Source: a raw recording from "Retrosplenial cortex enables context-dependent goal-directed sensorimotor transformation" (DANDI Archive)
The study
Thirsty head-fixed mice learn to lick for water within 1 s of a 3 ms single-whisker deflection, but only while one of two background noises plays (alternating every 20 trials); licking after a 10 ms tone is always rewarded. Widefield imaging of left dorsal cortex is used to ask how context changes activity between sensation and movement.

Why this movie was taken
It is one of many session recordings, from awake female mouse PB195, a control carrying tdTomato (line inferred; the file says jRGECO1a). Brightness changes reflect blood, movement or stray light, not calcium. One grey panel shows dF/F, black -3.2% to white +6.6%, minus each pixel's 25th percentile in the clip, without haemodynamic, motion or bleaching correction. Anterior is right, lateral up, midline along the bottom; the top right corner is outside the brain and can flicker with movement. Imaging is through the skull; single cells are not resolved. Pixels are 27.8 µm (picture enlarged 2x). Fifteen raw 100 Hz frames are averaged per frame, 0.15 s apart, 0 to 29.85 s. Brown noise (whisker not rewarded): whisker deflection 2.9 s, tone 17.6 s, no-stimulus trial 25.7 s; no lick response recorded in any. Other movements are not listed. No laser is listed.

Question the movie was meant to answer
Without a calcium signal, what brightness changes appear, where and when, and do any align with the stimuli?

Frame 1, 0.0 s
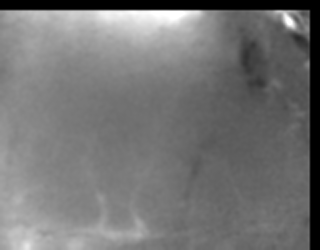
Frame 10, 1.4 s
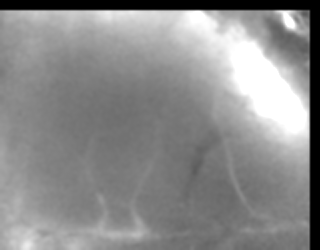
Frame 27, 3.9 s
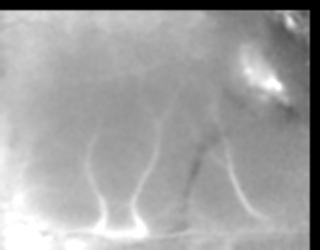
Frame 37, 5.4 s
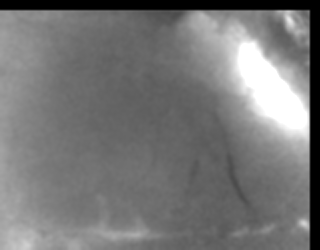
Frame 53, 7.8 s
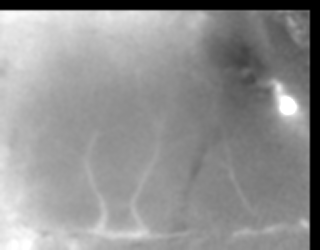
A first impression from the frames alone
Veins swing most, cortex less, and the broader vessel perhaps hardly at all: a ranking expected of blood oxygenation. In the frames the veins are brighter than cortex when cortex is bright (3.9, 11.8, 15.9 s) and darker when it is dim (25.5-29.9 s). The broader vessel does the reverse. The notes call this opposition (contrast correlation about -0.9, no measurable lag). A simpler reading is that the vessel's own signal barely changes while its surroundings rise and fall, which by arithmetic gives a mirrored, zero-lag contrast. Known physiology: arterial blood stays nearly fully oxygenated, while venous and capillary deoxyhaemoglobin varies, and deoxyhaemoglobin absorbs red emission strongly. The inference is that a BOLD-like oxygenation signal, not volume alone, drives the hemisphere cycles, and that the vessel is an artery. If so, calcium-free tdTomato would separate arteries from veins by how much they fluctuate, and a single global haemodynamic correction would fit neither. Displacement clearly adds to it near 3.0 s and after 18 s.

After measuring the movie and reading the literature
Veins swing most; the "artery" is unproven
In one mouse whose brain glows without reporting calcium, veins flicker about 15-40% more than the cortex beside them and one broad streak about 15-25% less; pixel noise hints that the streak is brighter at rest, so it cannot be called an artery on this evidence.

The mouse carries a fluorophore blind to calcium, so brightness changes come from blood, movement or stray light. The reader proposed that veins swing most, cortex less, and a broad vessel hardly at all, as expected if the broad one is an artery and oxygenation drives the cycles. The tests that would settle this (raw mean image, second wavelength, flow labelling) cannot be run on these files.

The ranking is seen. Three of three traced veins swing more than their flanks (slopes 1.16-1.27) and the one broad streak less (0.76), with r 0.97 or more. The order survives frame-to-frame differencing and recurs in two other movies of this mouse. "Hardly at all" is wrong: the streak moves about three quarters as much as cortex, in the same direction. The reader's arithmetic survives: the mirrored contrast is a smaller swing seen against a larger one.

The artery reading is weaker. Percent change divides by resting brightness, which the movie hides. Brighter pixels should have smaller relative noise, and noise is lower along the streak in three of three movies of this one mouse (0.85, 0.87, 0.91 of flanks; z -4.3, -2.7, -2.2). A synthetic bright band behaved similarly. The streak thus appears brighter than cortex at rest, whereas an artery should look dark under 563 nm excitation (wavelength; absorption is established knowledge). In this movie it also damps fast edge glow as much as the hemisphere cycles.

Several results cut against this. If the extra brightness is constant it covers only about 60% of the shortfall. Slope does not follow noise across the whole field, and binned noise is not monotonic. In the laser movie the glow test behaves differently: the top of the anterior vein falls to 0.81, where a dark line should exceed one. The glow test had no ordinary-cortex null. Opposed motion signals hold for the parallel vein only. None of three other mice shows an equally clear streak. I put the bright-structure account at about 50%, an artery of either kind at about 37%. The structure's identity is untested.

Vein excess recurs by map in two other control mice and fits blood absorption, but one wavelength cannot divide oxygenation from volume, and a dark baseline may add to it.

The passages I read of the source paper use these controls only for absent evoked responses. Ma and colleagues already describe vein whitening, weak arteriole contrast in red light, and separation by dynamics; Pisauro and colleagues found vessel pixels need different weights. The decisive test is simple: view the raw mean image. If the streak is dark, the artery account recovers.

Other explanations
A. Artery with nearly constant blood (the reader's): ~25%. For: lower slope, same sign, zero lag; Ma 2016 reports minimal arteriole contrast at 630 nm. Against: excitation is 563/9 nm, where both haemoglobins absorb strongly (established knowledge), so an artery should be dark at rest, while noise suggests bright. A constant absorber over fluctuating light divides out of dF/F and gives slope 1 (inference).
B. Artery dilating while cortex brightens: ~12%. Would push slope below 1; zero lag at 0.15 s does not exclude it. Against: the same baseline argument; equal damping of fast glow in this movie only.
C. Displacement alone: ~5%. Real asymmetric jumps occur, larger relative to the signal in the other PB195 movies. Against: near-symmetric slope profile, same slope in both halves, repeats in other sessions.
D. Vein excess is just 1/F0 scaling: ~15%. For: checks. Against: posterior-vein noise is up only 3-10% while slopes are up 16-29%; vein noise may itself be inflated by leaked signal contrast (inference); no whole-field slope-noise relation.
E. Oxygenation rather than volume drives the hemisphere cycles: cannot tell from one wavelength; stray light and movement also enter.
A, B and (2) compete for the streak; the remainder is unnamed causes.

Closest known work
NEAREST: PMC5003860 (Ma 2016; opened, passages read): veins whiten at 630 nm as deoxyhaemoglobin washes out, arterioles have minimal 630 nm contrast, compartments are unmixed by time course. Same: the vein/artery expectation and separating vessels by dynamics. Differs: multi-wavelength reflectance and evoked responses; here one-colour tdTomato through skull. It also warns that unsubtracted background corrupts fluorescence ratios. Left as new: only the measured slopes in this control, and the use of pixel noise to question the streak's identity.
PMC4922613 (opened, passages): large global fluctuations in awake mouse cortex in green light; pixelwise weights differed strongly between vessels and nearby pixels. Closest to "one global correction fits neither".
PMC11931294 (opened, passages): artery, vein, parenchyma, draining and meningeal vein in awake mice; volume responses differ by compartment. Differs: locomotion-locked, identified vessels.
PMC12119086 (opened, passages): GFP haemodynamic occlusion, spatially heterogeneous; no artery/vein ranking in the passages.
PMC11177117 (opened, passages): two-reflectance jRGECO1a system; no vessel ranking seen. PMC5559068, PMC13012183 (opened, keyword passages): cleared skull; nothing on a bright suture.

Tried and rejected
Robust (median) noise variance: 8-bit steps quantise it; replaced by trimmed mean squares with shifted-curve nulls. Noise as a general predictor of slope: pixelwise r 0.13-0.24 in five control movies, barely above its shifted nulls here (0.136, largest null 0.128), and 0.042 in the jRGECO1a mouse, inside its nulls. Binned noise is not monotonic here: pixels with slope 1.04-1.08 also have low noise (0.901), and in PB188 low-slope pixels are not quieter (1.002 against 0.977). Large scale: no consistent relation (r -0.04, 0.05, -0.07, 0.53, -0.10, -0.24 over six movies). Predicting streak displacement from veins: R2 only 0.26-0.45.
PROCESSING. The slope ranking comes from dF/F, so dividing by an unseen F0 could produce part or all of the streak's low slope; that is my leading account. Subtracting each pixel's 25th percentile only shifts offsets. Fifteen-frame averaging removes faster signals and limits lag to 0.15 s; 0.8 px smoothing and skull blur widen the streak. The 30 s excerpt is not the cause: the streak repeats in two other sessions of the mouse.

